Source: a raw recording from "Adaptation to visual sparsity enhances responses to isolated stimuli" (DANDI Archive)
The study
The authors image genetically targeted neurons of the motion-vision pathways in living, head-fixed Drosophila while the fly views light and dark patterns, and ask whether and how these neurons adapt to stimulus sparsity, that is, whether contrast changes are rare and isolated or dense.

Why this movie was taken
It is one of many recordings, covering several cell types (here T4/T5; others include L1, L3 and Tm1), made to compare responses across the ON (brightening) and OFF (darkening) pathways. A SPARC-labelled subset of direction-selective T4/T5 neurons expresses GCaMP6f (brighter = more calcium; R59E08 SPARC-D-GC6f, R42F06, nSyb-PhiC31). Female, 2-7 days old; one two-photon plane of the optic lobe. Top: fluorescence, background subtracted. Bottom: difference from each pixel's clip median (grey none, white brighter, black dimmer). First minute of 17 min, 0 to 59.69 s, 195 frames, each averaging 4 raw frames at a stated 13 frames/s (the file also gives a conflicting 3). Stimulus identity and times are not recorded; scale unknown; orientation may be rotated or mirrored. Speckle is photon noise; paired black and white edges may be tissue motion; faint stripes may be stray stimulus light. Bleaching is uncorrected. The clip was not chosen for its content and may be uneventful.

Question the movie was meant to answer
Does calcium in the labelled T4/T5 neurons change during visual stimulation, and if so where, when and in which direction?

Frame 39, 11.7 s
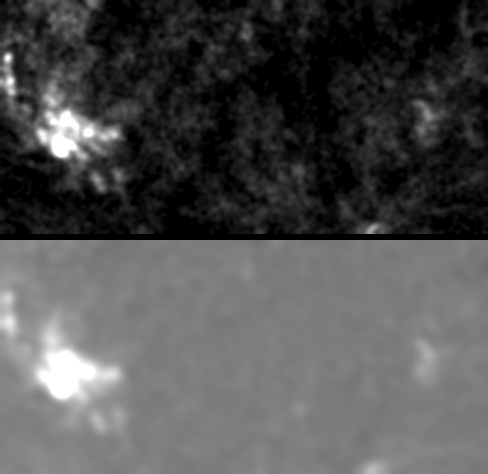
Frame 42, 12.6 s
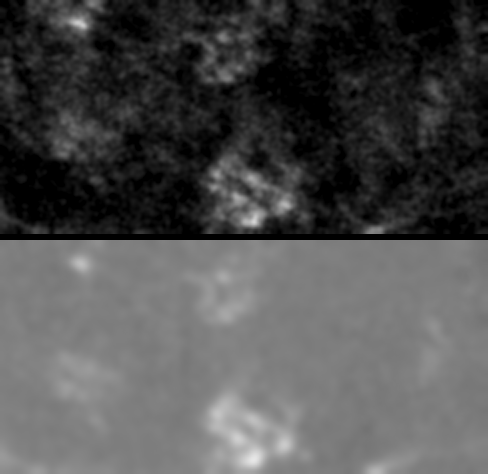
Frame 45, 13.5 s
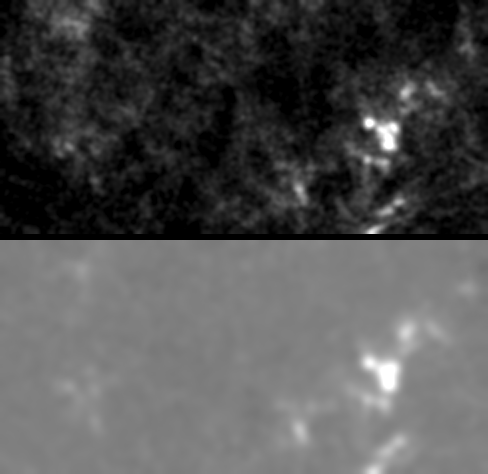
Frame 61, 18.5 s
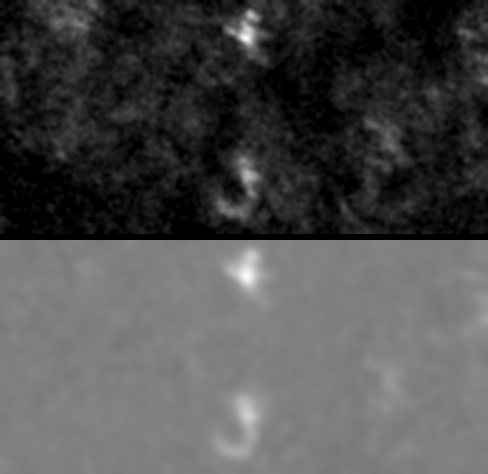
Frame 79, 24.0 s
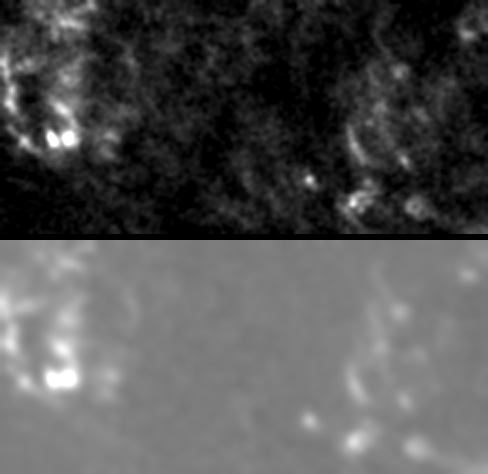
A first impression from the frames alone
A flank fibre pair fires every 24.6 s, regardless of sweep direction. Seen: the same two thin lines appear at 10.2, 34.8 and 59.7 s with the same shape and position, two equal intervals of about 24.6 s (twice the sweep period). They are absent in the frames shown near the half-interval (22.2, 45.8 and 47.7 s). At 10.2 s they precede a forward sweep, but at 34.8 s a reversed sweep is still at the gap, so they are neither a prelude to a sweep nor part of its ordered map. Inference: they may report a feature shared by alternate stimuli, such as polarity, a luminance step or orthogonal motion. Their smooth, unbeaded look suggests passing axons, so their receptive field may lie away from the neighbouring arbor.

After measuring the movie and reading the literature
Two fibres light up in alternate visual sweeps
In one fly, two thin fibres in the motion-vision centre lit up in two of the four sweeps of activity, one in each direction, and again as the cycle restarted; this fits a response to a stimulus feature shared by alternate sweeps, such as brightening or darkening, but the stimulus was not recorded.

What could not be tested comes first. Stimulus polarity and direction are not logged, later cycles are not in the clip, and the pair cannot be found in another fly. Cause and mechanism are therefore inference.

What is seen: in one fly with sparsely labelled T4/T5 motion neurons, calcium sweeps cross the plane four times, twice one way and twice reversed. Two thin fibres at the left edge brighten around sweeps 1 and 3, two of four, and again as the pattern restarts at 59 s. Three strong events of 17-19 robust SD are spaced 24.6 and 24.2 s apart, with none at the half-intervals in any frame. The first reader's observation holds.

Its reach is smaller than the title says. The full pattern recurs at about 49 s, so the third event largely repeats the first. Direction independence rests on one reversed event. The lower fibre also flickers at 0.3-1.5 s, off the series. Nor is the pair a unit: the upper fibre rises about 0.4 s before the lower in both forward events, but near-simultaneously in the reversed one, where it instead falls later. Some dependence on direction is suggested, but a reversed onset is not shown, and neighbouring arbor light may add to the late upper signal.

Why alternate sweeps? In both flies with a usable map, places active only in epochs 1 and 3 exceed a spatial-shift null at the main threshold (163 vs 42, p 0.002; 88 vs 32, p 0.038), and the quiet states after sweeps 1 and 3 match (r 0.72 and 0.39). A shared feature such as polarity would do this. Against it, epochs 2 and 4 show no such excess in this movie (9 vs 37) and only at a loose threshold in the other. The second fly loses the 1+3 excess at the strictest threshold. This movie also has places grouped by the two reversed sweeps (117 vs 45, p 0.032), and other quiet states disagree between flies. The pair also fires about 1 s before the sweep reaches its edge in both directions, unexplained.

Could processing make it? Averaging four frames sets a step of 0.31 s: too coarse for the 0.1 s onset difference in the reversed event, irrelevant to 1.5-2 s events. Smoothing and single-plane imaging can mix neighbouring light. The one-minute excerpt limits the count and cuts the third event. Sideways shift is slightly greater during events, but tissue match is kept and no fibre pixel saturates.

Nearest opened paper: PMC5582866, on ON/OFF and direction-selective T4/T5 cells. What remains new is one pair with near-equal responses to opposite sweeps; 17% of responsive pixels are equally balanced, so it is not exceptional.

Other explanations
1) Leading border of a bar or a feature ahead of the main sweep, 0.15: would give about 1 s lead both ways, but places at x 300-470 also turn on with the pair at 9.5 s. 2) A brief whole-field luminance step or other unlogged stimulus component, 0.15: fits that co-activation; untested, and itself an alternate-epoch feature. 3) Passing axons with remote receptive fields: compatible with the main reading; smooth look only, unmapped. 4) Vertically tuned cells responding weakly to both horizontal directions: compatible, untested. 5) Tonic luminance state: unlikely, the pair is on 1.5-2 s, not about 12 s. 6) Focus or movement, 0.04: shift during events is slightly above quiet but the quiet patch is retained and nearby lines rise at different times. 7) Spontaneous coincidence, 0.06: only three events, and one small off-series event. 8) Neighbouring arbor light: excluded for the first event, where lines precede the arbor; may produce the upper fibre's late peak in the reversed event and so part of the timing difference. Rivals 1 and 2 overlap with the main reading; the numbers do not sum to one.

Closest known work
Nearest opened: PMC5582866. Same: T4 responds to ON and T5 to OFF, four directional subtypes. Differs: direction selectivity about 0.8 at known directions across cells; here 2 fibres respond about equally to two opposite sweeps of unknown stimulus. Left as new: only this one example in one fly. PMC8371135 (opened): contrast-opponent T4/T5 receptive fields; no such fibres. PMC8967382 (opened): sustained luminance signals in L1 and L3, a possible source of slow states; lamina cells, not T4/T5. PMC6917495, PMC6338461: not opened, abstracts only.

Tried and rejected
Firing at half-intervals: absent in every frame. Drift, per-frame focus proxy, saturation: no sufficient artefact. My earlier claim that the fibre order reverses with direction: narrowed, onset reversal did not hold across 32 measurement choices. My earlier statement that alternate-epoch activity is common for both pairings: narrowed by the spatial-shift test; epochs 2+4 fail in the main movie. Spectral line at 24.6 s: not run, three events cannot support it. Later cycles: only the first minute is available. Polarity from L1, L3 or Tm1 movies: different stimulus timing.

